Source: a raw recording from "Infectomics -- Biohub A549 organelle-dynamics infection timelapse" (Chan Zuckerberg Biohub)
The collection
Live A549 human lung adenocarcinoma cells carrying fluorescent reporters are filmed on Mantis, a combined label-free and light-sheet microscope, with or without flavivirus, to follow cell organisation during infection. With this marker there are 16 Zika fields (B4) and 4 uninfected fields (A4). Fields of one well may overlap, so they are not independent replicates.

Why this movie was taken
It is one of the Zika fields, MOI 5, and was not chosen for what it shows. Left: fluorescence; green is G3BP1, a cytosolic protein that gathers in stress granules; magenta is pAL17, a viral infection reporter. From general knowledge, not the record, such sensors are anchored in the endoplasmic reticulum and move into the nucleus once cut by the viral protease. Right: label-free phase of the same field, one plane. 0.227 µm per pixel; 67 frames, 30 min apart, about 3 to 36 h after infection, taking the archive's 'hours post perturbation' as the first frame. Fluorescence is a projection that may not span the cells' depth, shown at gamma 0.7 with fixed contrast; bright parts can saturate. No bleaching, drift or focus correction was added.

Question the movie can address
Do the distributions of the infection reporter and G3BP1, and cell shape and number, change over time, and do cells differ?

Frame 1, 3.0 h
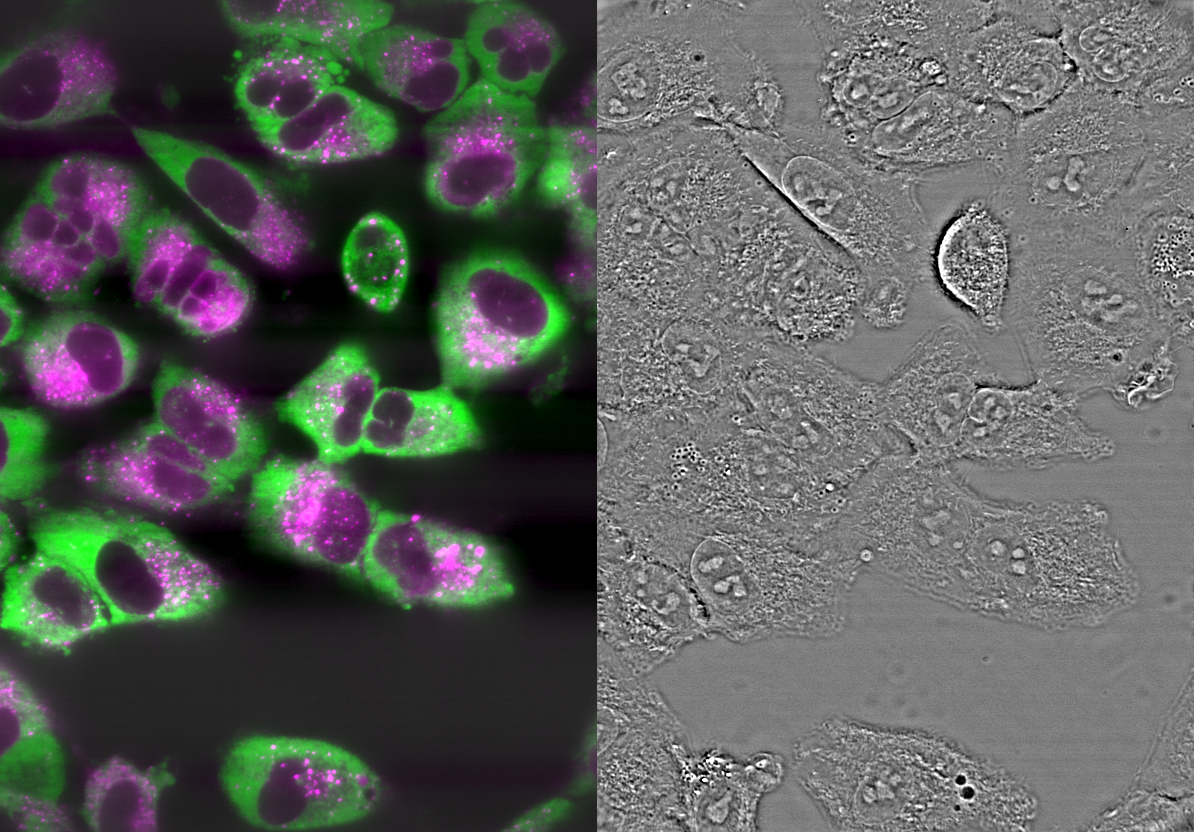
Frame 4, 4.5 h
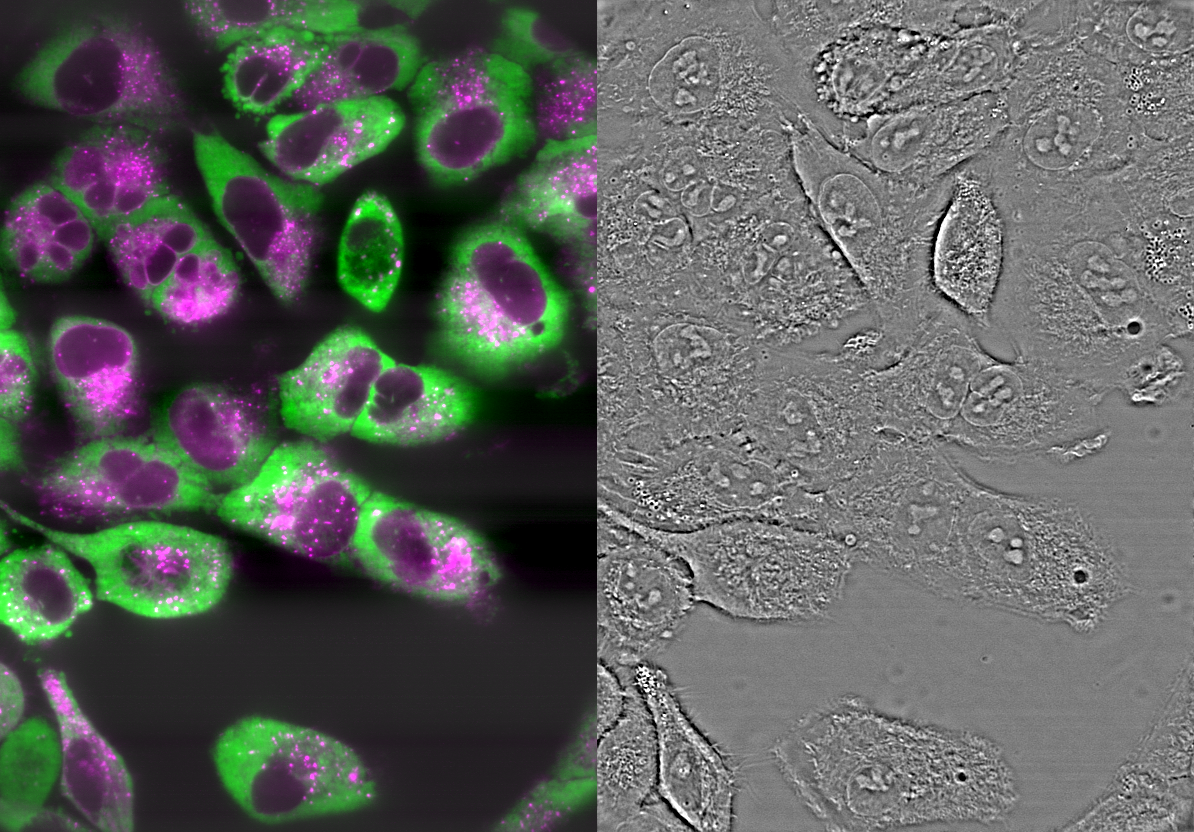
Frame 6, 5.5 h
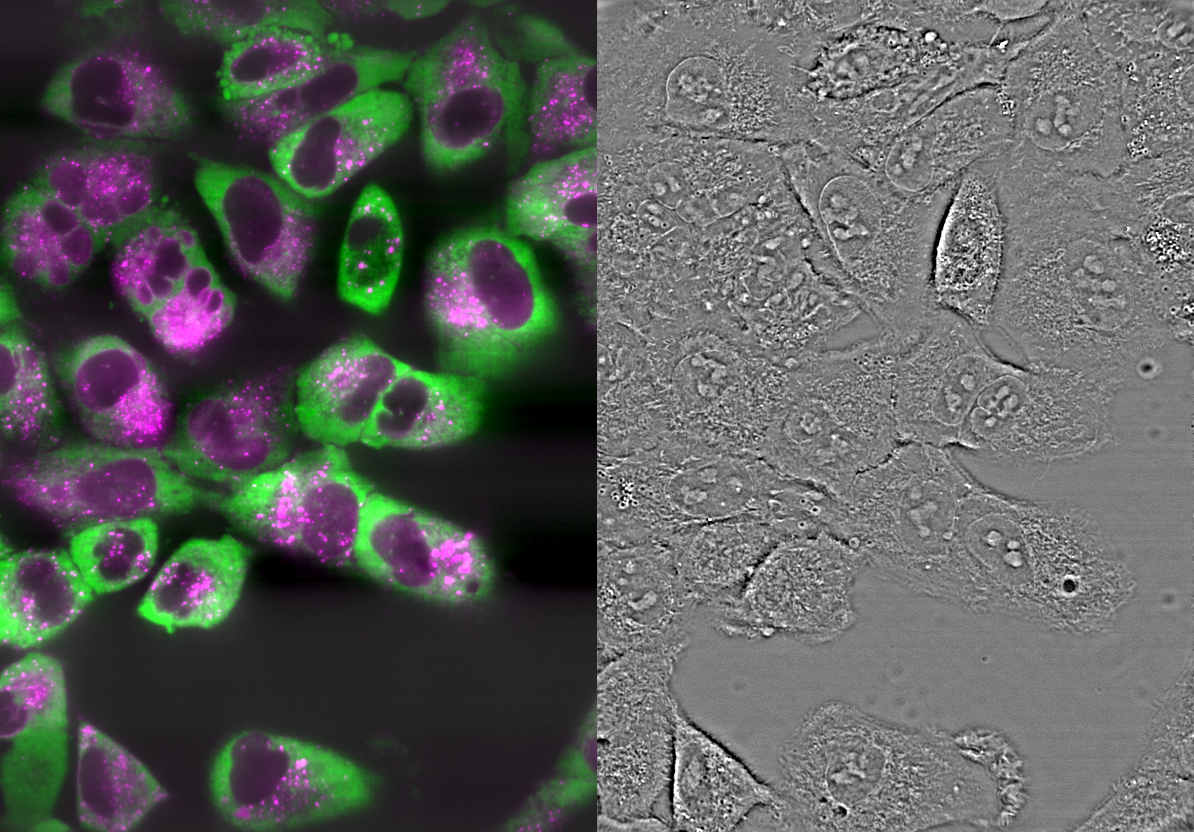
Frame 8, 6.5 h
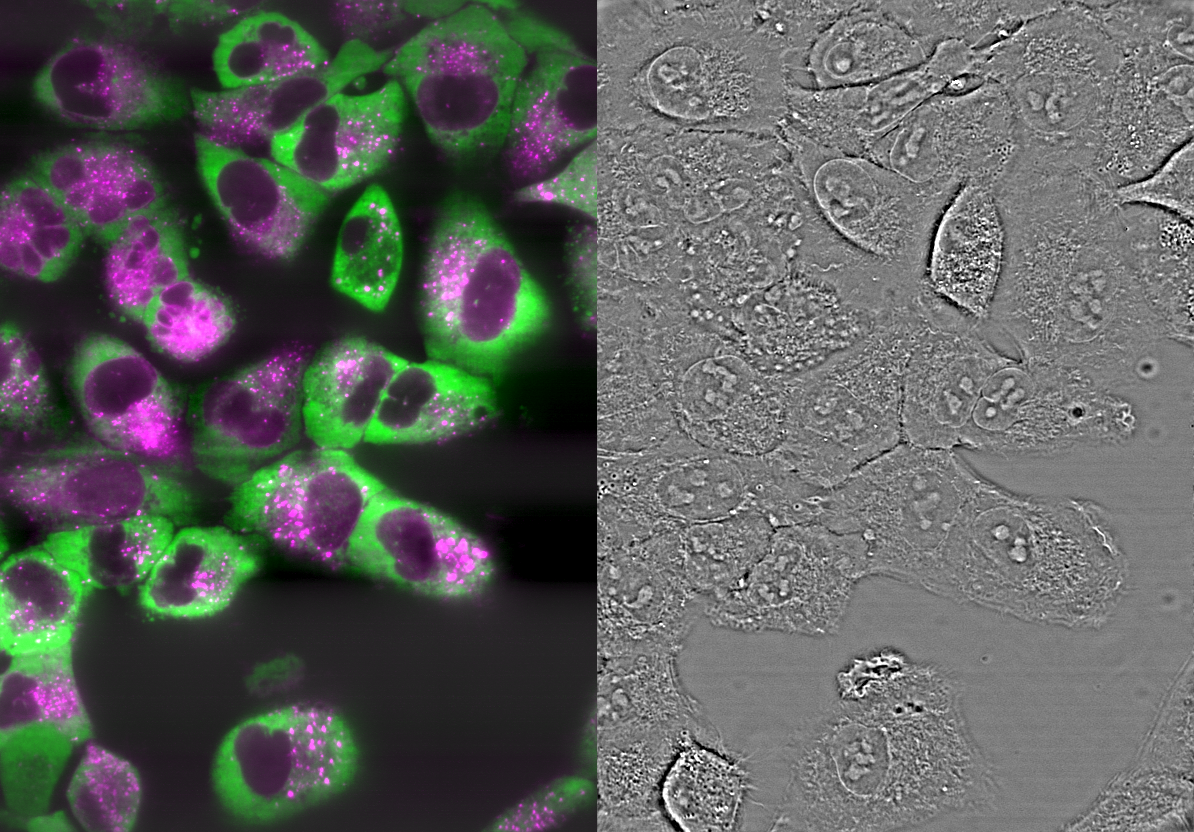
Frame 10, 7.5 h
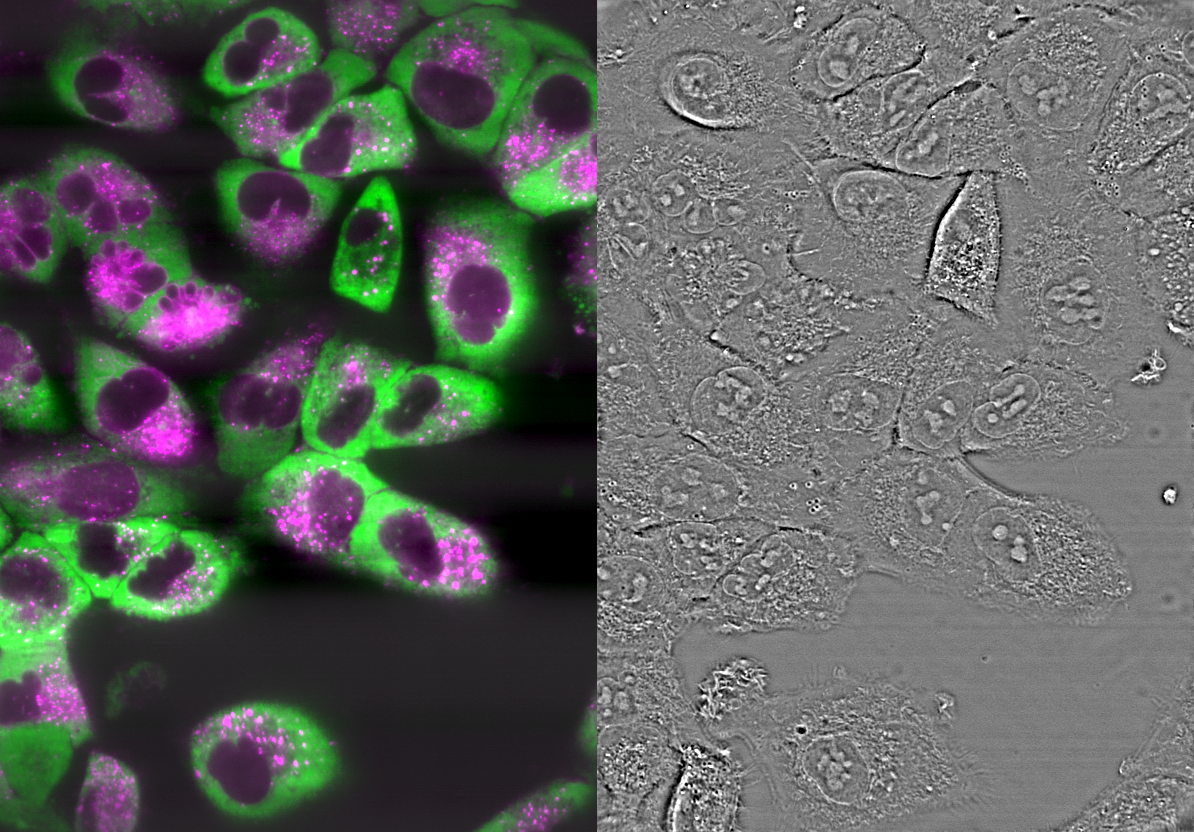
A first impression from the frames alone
Touching neighbours release the reporter about 15 h apart, roughly the time one viral cycle might take. Seen: one nucleus fills from about 10-12 h and stays the brightest in the field. Its touching partner stays dark until about 27 h, then fills gradually while its own perinuclear reporter fades. A small neighbouring nucleus stays dark, so the whole field did not brighten. Inference: the late cell may have been infected by progeny from its neighbour, or may have held an early infection in check. The partner had a large uncleaved pool throughout, so lack of reporter is not the cause. One pair cannot separate these explanations.

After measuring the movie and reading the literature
Touching cells show infection about 15 hours apart
In one pair of touching lung cells exposed to Zika virus together, signs of viral activity appeared about 13 to 15 hours apart; late cells also occur in the other fields, and nothing here shows that one cell infected the other.

What could not be tested comes first. Nothing in this movie traces virus from cell to cell, and no condition blocks a second round, so the cause of the delay is unknown. The spatial tests are small and do not settle it.

What is seen is clear. In one pair of touching cells the reporter rises in one nucleus from 12.5 h and in the other from 28.0 h (about 27 h by eye). Half-rise times are 16.0 and 28.6 h, so the gap is 12.6-15.5 h by the measures used. The late nucleus fills while its surroundings dim: the fraction of the surrounding ring dimmer than the nucleus goes from 0.31 at 26 h to 1.00 at 34 h. Projection could explain the faint signal over this nucleus before 10 h, but not this fill. The field mean is steady, against bleaching or display change.

Three details differ from the first reading. The small neighbour does not stay dark. Other cells near the late one had already filled. The late cell's perinuclear pool had shrunk well before its onset. At the end the late cell seems to enter mitosis (inference).

Late onset is not peculiar to this cell. Of 27 onsets called from 93 tracks in four Zika fields, 6 came at 26 h or later, at least one per field; two uninfected fields gave none in 35 tracks. I could not show that the Zika fields do not overlap, because the overlap test failed its own positive control.

Is such a gap usual between neighbours? Across whole fields 11 of 82 onset pairs differed by 12 h or more. Among 15 nearby pairs only this one did; the other 14 differed by 7.5 h or less. Roughly two were expected, so one is compatible with chance, but the nearby pairs lean towards similar timing (p=0.067) and snapshots in two of four fields agree. The pair is thus unusual among the few neighbours tracked. Late cells showed no significant excess of positive neighbours, in four to five cells, and one cell elsewhere stayed dark beside filled ones.

I think an asynchronous start, without the touching neighbour as cause, is most likely (65%). Progeny from that neighbour is possible (about 8-10%); virus from the rest of the well, late entry and slow replication are not separable.

The nearest paper opened, PMC5850402, filmed Zika in A549 cells with the same kind of reporter, and its positive fraction rose until about 28 h. Asynchrony is therefore known. Only this pair's timing is left as new, and one pair cannot carry a mechanism.

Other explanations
Causes, rough guesses, exclusive of each other:
(a) Progeny from the touching early neighbour: 10%. For: 12.6-15.5 h is compatible in time; the late rise is sharper (time constant 0.9 against 2.6 h). In late cells positive neighbours were 0.66 against 0.50 in other negative cells one hour before (n=5, p=0.15), the direction spread predicts. Against: six hours before, 0.37 against 0.45 (n=4, p=0.76); other positive cells were near; in other3 one cell next to filled nuclei stays dark to the end (by eye). All weak.
(b) Progeny from elsewhere in the well: 35%.
(c) First-round infection that entered late, at low dose, or replicated slowly or under restraint: 45%. (b) and (c) are not separable here.
(d) Reporter limits or artefact: under 10%. The late cell held visible reporter before 27 h. Against a clean reading: its final amplitude is small (0.19 against 0.57) and its pool had shrunk. Control false positives above ratio 2 were 14 of 3,305 detections.

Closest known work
PMC5850402 (passages opened): nearest. A549, Zika, live protease-released nuclear reporter. First nuclear signal at 8-9.5 h; the positive fraction rises to about 28 h, then plateaus (text citing Fig. 4f,g). MOI 10, not 5. What is left as new is only the timing of one touching pair; I did not see neighbour timing in the passages read.
PMC9640912 (passages opened): dengue, U2OS; start about 8 h, mean half-maximum about 14 h; Fig. 7D caption gives half-maximum times for individual cells.
PMC12336820 (passages opened): two cleavage sites in the same dengue-infected cells give onsets of about 8 and 12 h, so reporter onset is not entry time.
PMC8402812 and PMC8100109: search openings only, not opened; variability between infected cells.

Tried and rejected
First segmentation missed most nuclei and was replaced.
Snapshot spatial autocorrelation: in main and other5 not significant at any usable time (main at 17.5 h failed); in other3 2 of 5 and in other2 3 of 5 times p<0.05 (0.007-0.036), with a fourth at 0.051 in other2. This suggests alike neighbours, but split nuclear lobes and multinucleate cells could produce it.
Onset-difference test: nearby pairs 4.0 against 5.4 h shuffled, 15 pairs, p=0.067; 8 of the 15 come from other5. Per-field tests had 0-6 cells.
Field overlap: phase template matching gave 0.12-0.23 between Zika fields, but a positive control of the same field 30 min later reached only 0.38, and 0.21 for its lower part, so the test cannot exclude overlap.
Onsets were called in 27 of 93 Zika tracks; 28 were negative throughout the time followed (many may be short) and the rest were uncalled. Very early, moving and dividing cells are under-sampled. 4 of 16 Zika and 2 of 4 control fields measured.

